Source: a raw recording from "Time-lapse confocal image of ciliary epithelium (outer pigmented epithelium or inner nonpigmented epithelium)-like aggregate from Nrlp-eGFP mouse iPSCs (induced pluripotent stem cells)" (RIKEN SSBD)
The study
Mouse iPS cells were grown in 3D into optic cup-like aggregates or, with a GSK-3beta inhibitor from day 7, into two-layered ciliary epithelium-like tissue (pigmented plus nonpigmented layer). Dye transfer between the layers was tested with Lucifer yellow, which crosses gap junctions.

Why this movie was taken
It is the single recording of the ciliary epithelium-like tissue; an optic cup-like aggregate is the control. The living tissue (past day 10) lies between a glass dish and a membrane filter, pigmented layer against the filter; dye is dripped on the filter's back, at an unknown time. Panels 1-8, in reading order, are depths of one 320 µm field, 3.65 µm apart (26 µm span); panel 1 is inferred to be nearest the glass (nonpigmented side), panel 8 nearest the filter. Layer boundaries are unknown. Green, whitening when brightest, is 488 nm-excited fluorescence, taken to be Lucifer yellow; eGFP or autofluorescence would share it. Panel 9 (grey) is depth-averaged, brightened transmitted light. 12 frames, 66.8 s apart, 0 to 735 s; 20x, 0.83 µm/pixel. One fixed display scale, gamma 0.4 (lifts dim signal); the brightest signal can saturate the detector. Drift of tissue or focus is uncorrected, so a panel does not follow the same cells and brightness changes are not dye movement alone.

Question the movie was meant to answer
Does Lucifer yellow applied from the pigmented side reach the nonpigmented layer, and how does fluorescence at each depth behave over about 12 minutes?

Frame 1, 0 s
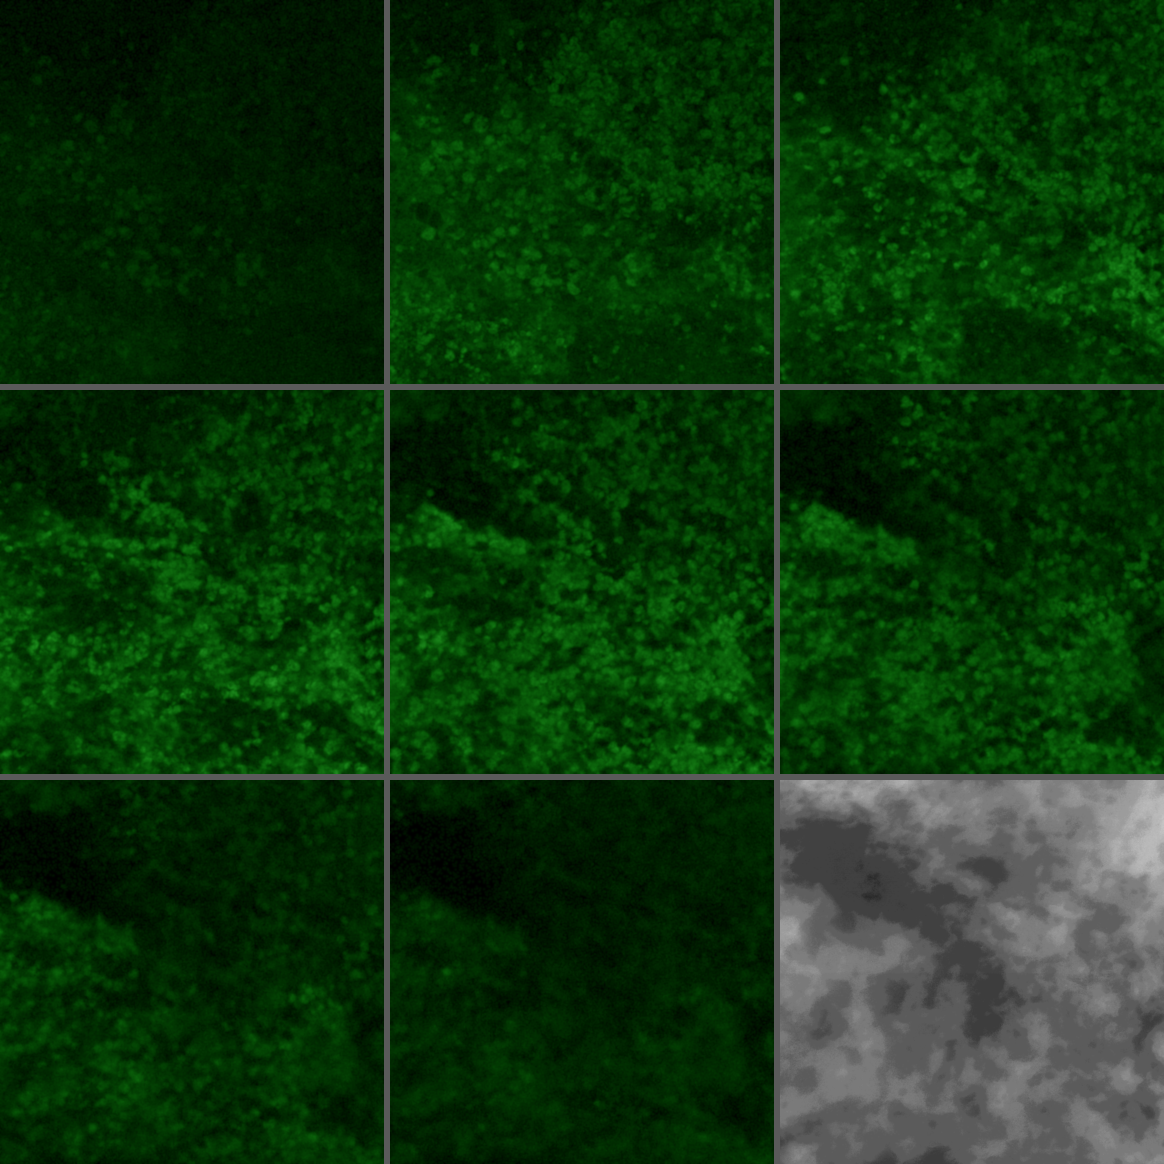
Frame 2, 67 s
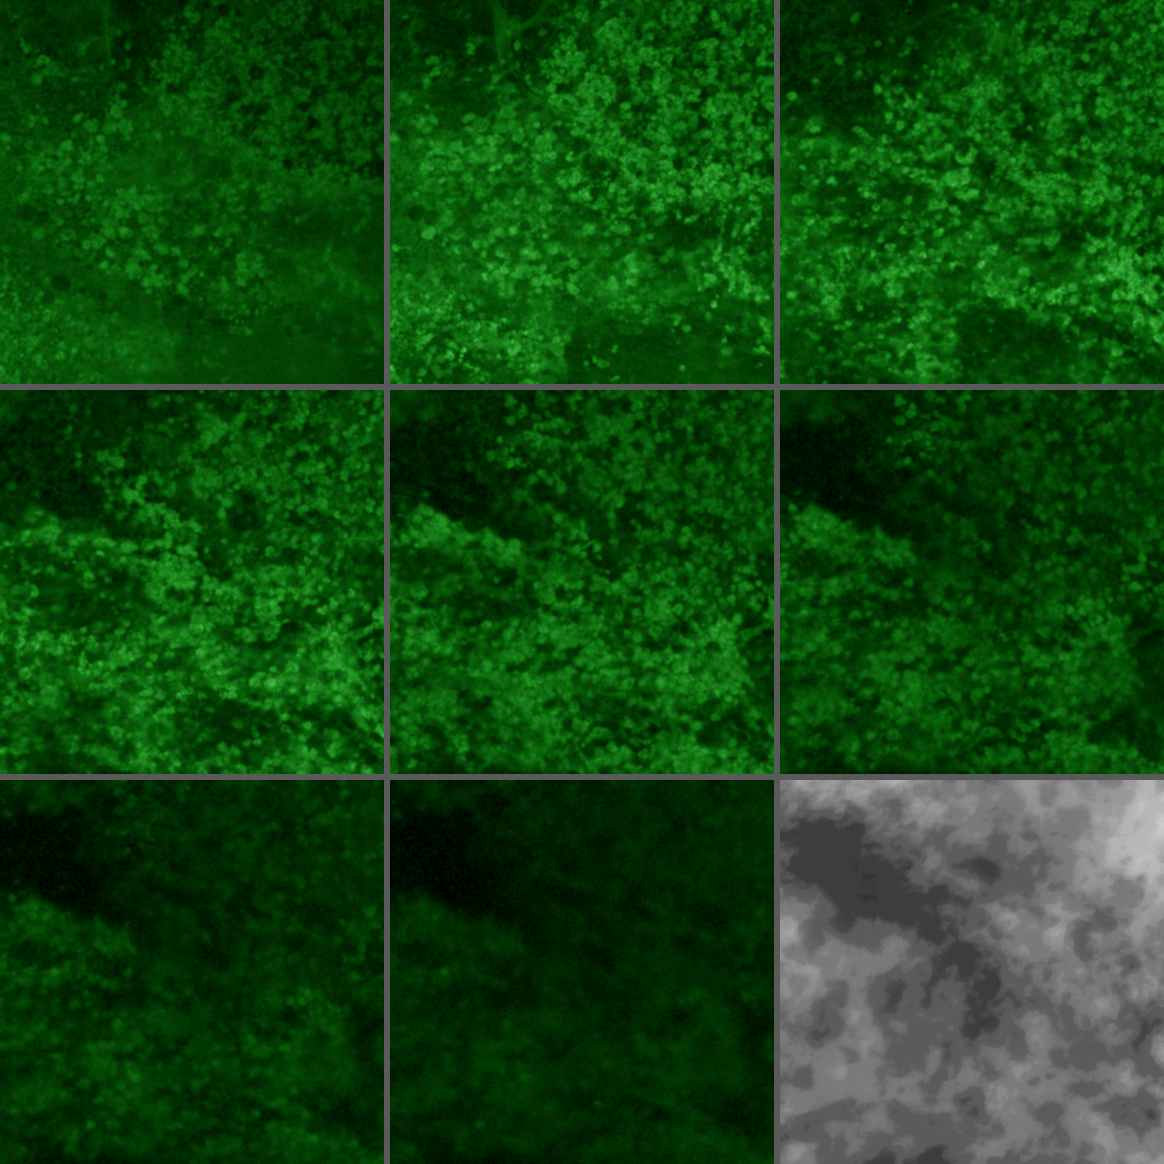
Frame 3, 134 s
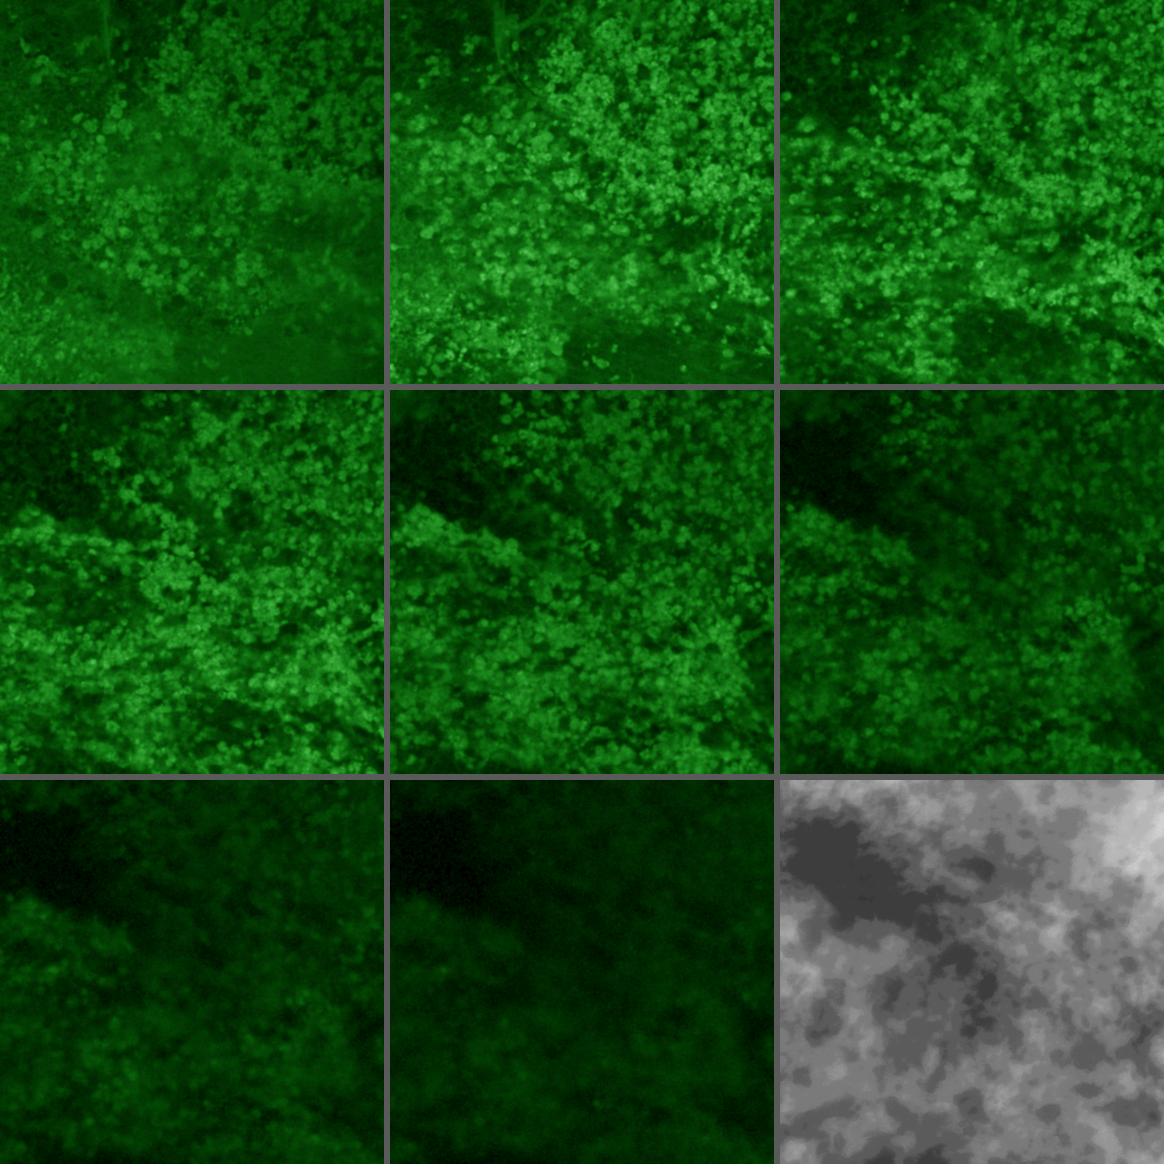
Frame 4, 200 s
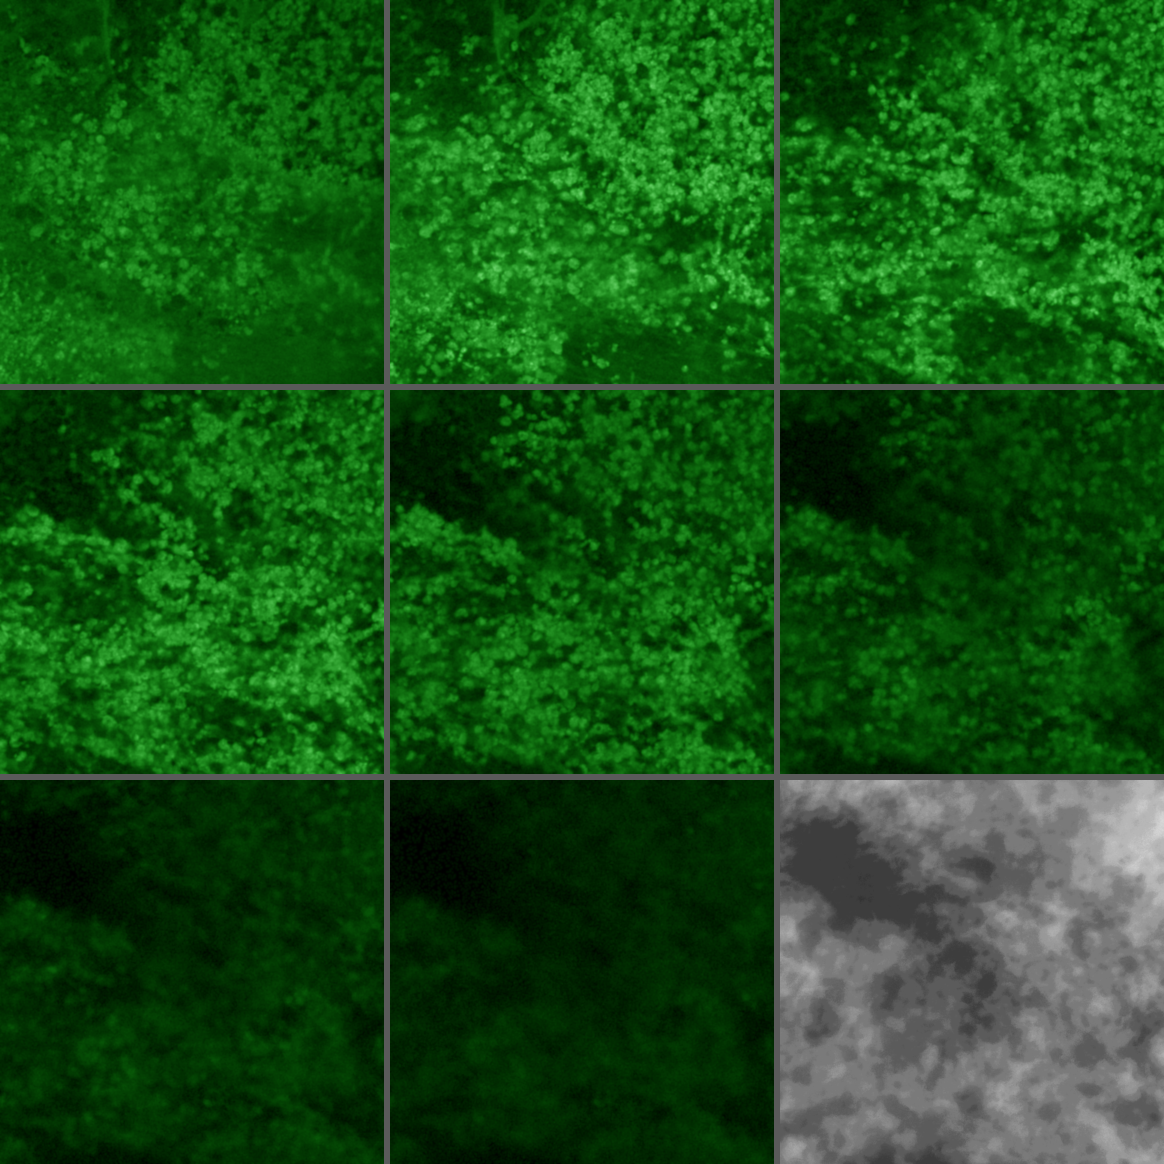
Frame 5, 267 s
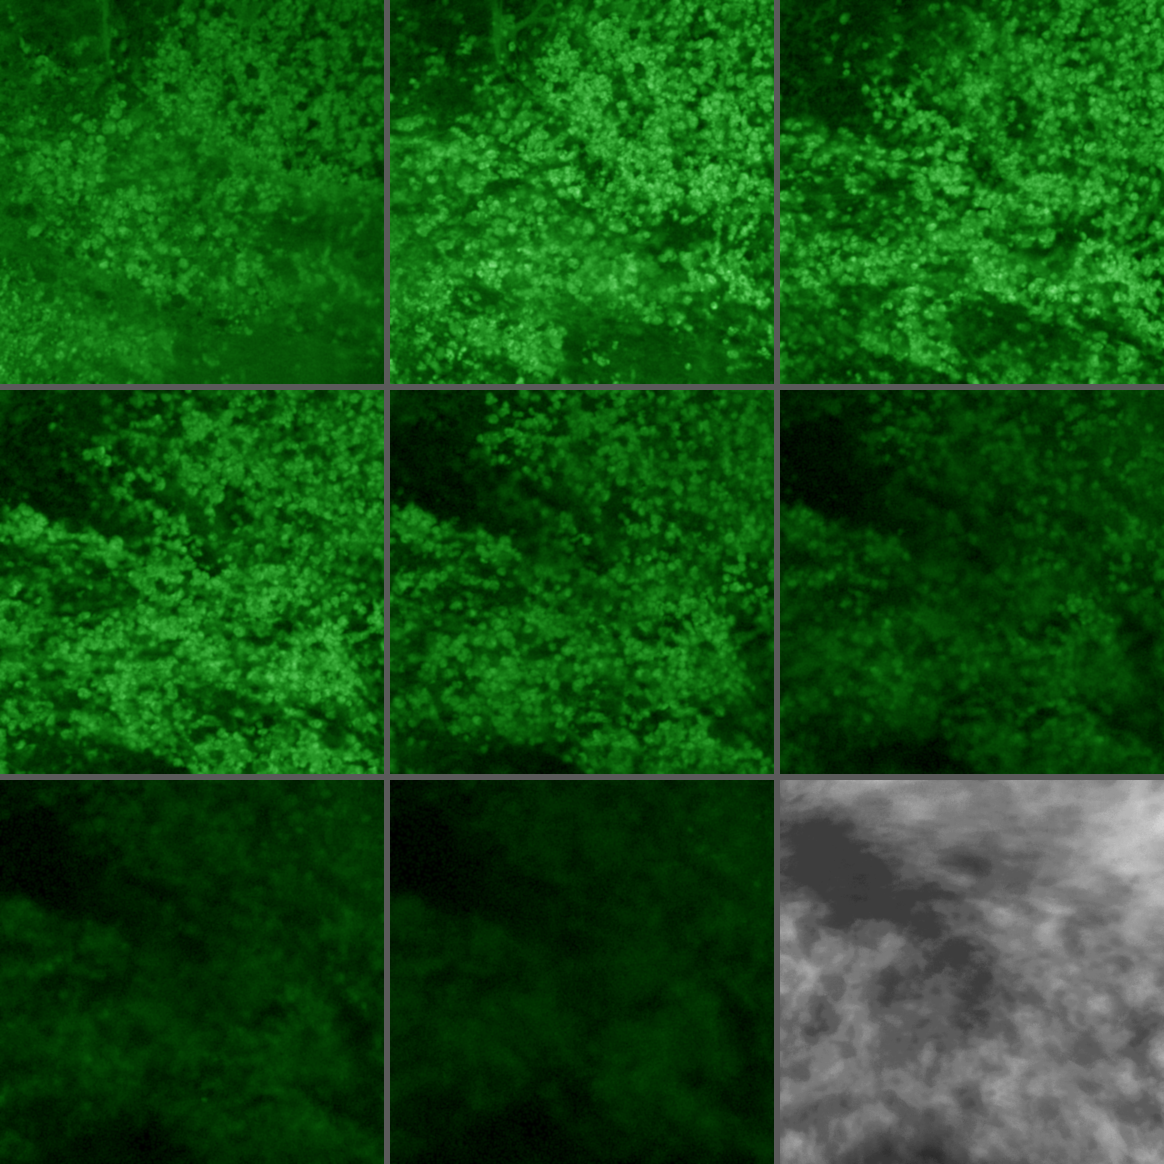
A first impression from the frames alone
Both abrupt rises fall on the first plane of a stack, so a physiological or instrumental origin needs a direct test. Seen: the first rise shrinks steadily in the order the depths are scanned (about ninefold in panel 1, 1.2-fold in panel 8). The second catches panel 1 part-way at 535 s, with the part scanned first still dim. Two rises landing on plane one of eight may be chance, but detector settling or an operator change between stacks would naturally land there. The second rise is also close to proportional: planes reach about 2.0-2.4 times the plane they replaced. Against this, transmitted light does not rise with either event and image grain has not coarsened, so dye remains the better reading. The within-plane profile could decide: a gain switch should give one sharp line across cells and gaps, and dye should give a graded rise that differs between cells.

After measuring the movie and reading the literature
Two brightening episodes are not detector gain
Twice in one recording the tissue glows much brighter, and noise and transmitted-light checks show that this is not a detector gain change and is most likely more dye, although the cause of the second rise is unknown.

What could not be settled comes first: there is no instrument log, the laser used for transmitted light is unknown, the time per plane is not recorded, and there is one recording with two events.

Both brightenings are real. Between the first two stacks panel 1 rises 9.5-fold and panel 8 1.24-fold. At 535 s panel 1 is mid-rise: its top rows have 2.3-fold to go, its bottom rows 1.14-fold.

Neither event is a detector gain change. Gain would make the image grainier at a given brightness. In 43 of 43 comparisons between frames 8 and 9, 41 of 41 between 8 and 10, and 44 of 44 between 1 and 2, the noise stays closer to unchanged; doubling frame 8 artificially does show the effect. Noise says nothing about laser power. Against the laser, transmitted light is flat at both events, where a ramp at the first would have halved it, provided the laser is shared.

For the second event a further test applies. Any instrument factor must be equal along a scan row, yet across one row band at the top of panel 1 the ratio runs 1.72, 2.63, 1.71. All 24 row bands of panels 1 and 2 vary more than twice as much as a simulated instrument ramp. Focus is the harder rival. About one plane of shift separates frames 8 and 9 and about 0.3 plane frames 9 and 10. A half-plane blend explains at most 1.19 of the 2.63-fold wedge in panel 1, but it could explain the size of the rise in panel 2, and 4 of 12 bands in panel 1 do not exceed a quarter-plane shift. Panels 4-8 rise by a nearly common 1.09-1.12, which fits focus or an instrument as well as dye.

The scan-order gradient of the first rise is what dye added shortly before recording would give, but the common onset is an assumption: it depends on 8.35 s per plane. The control also brightens in its first stack (1 of 1), with transmitted light falling.

The processing (smoothing, gamma, 8-bit display, saturation) cannot create the rises, since one fixed scale was used and saturated pixels were excluded from the ratios. It does hide 84 % of panel 1 in the f10/f9 test, so the wedge describes only the dimmer tissue.

Seen: more light, unevenly, without a gain change. Inferred: more Lucifer yellow. Untested: why a second dose arrived. The nearest opened paper, PMC9865367, shows stretch-induced dye uptake in nonpigmented cells; here a link to the displacement at frames 5-6 is speculation. Practical point: brightness after 468 s in this movie should not be read as steady transfer between layers.

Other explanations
- Detector gain or settling: 0 of 128 noise comparisons favour it; about 1-2 %.
- Laser or shutter change: against it are flat transmitted light at 2 of 2 events and, for the second, 24 of 24 row bands. About 6 % for the first rise, where only the transmitted-light test applies; 3 % for the second.
- Focus or tissue shift as sole cause of the second rise: f9 panel 1 matches f8 panel 2 best, and about 0.3 plane of shift remains f9 to f10, so focus certainly contributes. It does not produce the 2.63x wedge in panel 1 (at most 1.19x). About 9 %.
- Display rescaling: the record states one fixed scale and a rescale would scale noise like a gain; under 1 %.
- eGFP or autofluorescence: not separable spectrally; a 9-fold rise in about a minute is implausible (inference); about 2 %.

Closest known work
- PMC9865367 (opened at selected passages). Same: nonpigmented ciliary epithelium takes up a membrane-impermeant dye through connexin hemichannels after stretch, and its introduction states that the two ciliary layers are coupled by abundant gap junctions. Differs: porcine monolayers on flexible membranes, cyclic stretch, propidium iodide; no layered iPS tissue and no plane-by-plane imaging. What is left as new is only the clearing of a gain artefact in this one recording.
- PMC8198183 (search abstract, a check, not opened): Lucifer yellow transfer as a gap-junction assay in MDCK cells.
- PMC3758648 (search abstract, a check, not opened): effects of confocal parameters on image quality, different purpose.

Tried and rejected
- Common onset 1-2 s before recording: withdrawn as a finding. It holds only with 8.35 s per plane (123 of 160 blocks) and fails at 6 or 4 s (43 and 27 of 160); subtracting a baseline also moves it.
- Non-monotonic order of f10/f9 across panels 2-3 as evidence against an instrument: withdrawn, since about 0.3 plane of axial shift was found.
- Within-row test in panels 4-8: not used, since steady-frame scatter reaches 0.045-0.148.
- Panel 2 amplitude as evidence: withdrawn (focus null 1.2-1.6x).
- f9/f8 row profiles: too sensitive to depth matching to date the second onset.
- Linear-uptake onset: drifts to -63 s in panel 5; exponential fit unstable in panel 6.
- Single-row switch line in the control: small transmitted step near row 80, no matching clear fluorescence step.
- Noise in sharp, bright planes: structure raises it. The lowest f9/f8 noise ratio, 0.68, is panel 3's brightest bin, where f9 is blurrier.

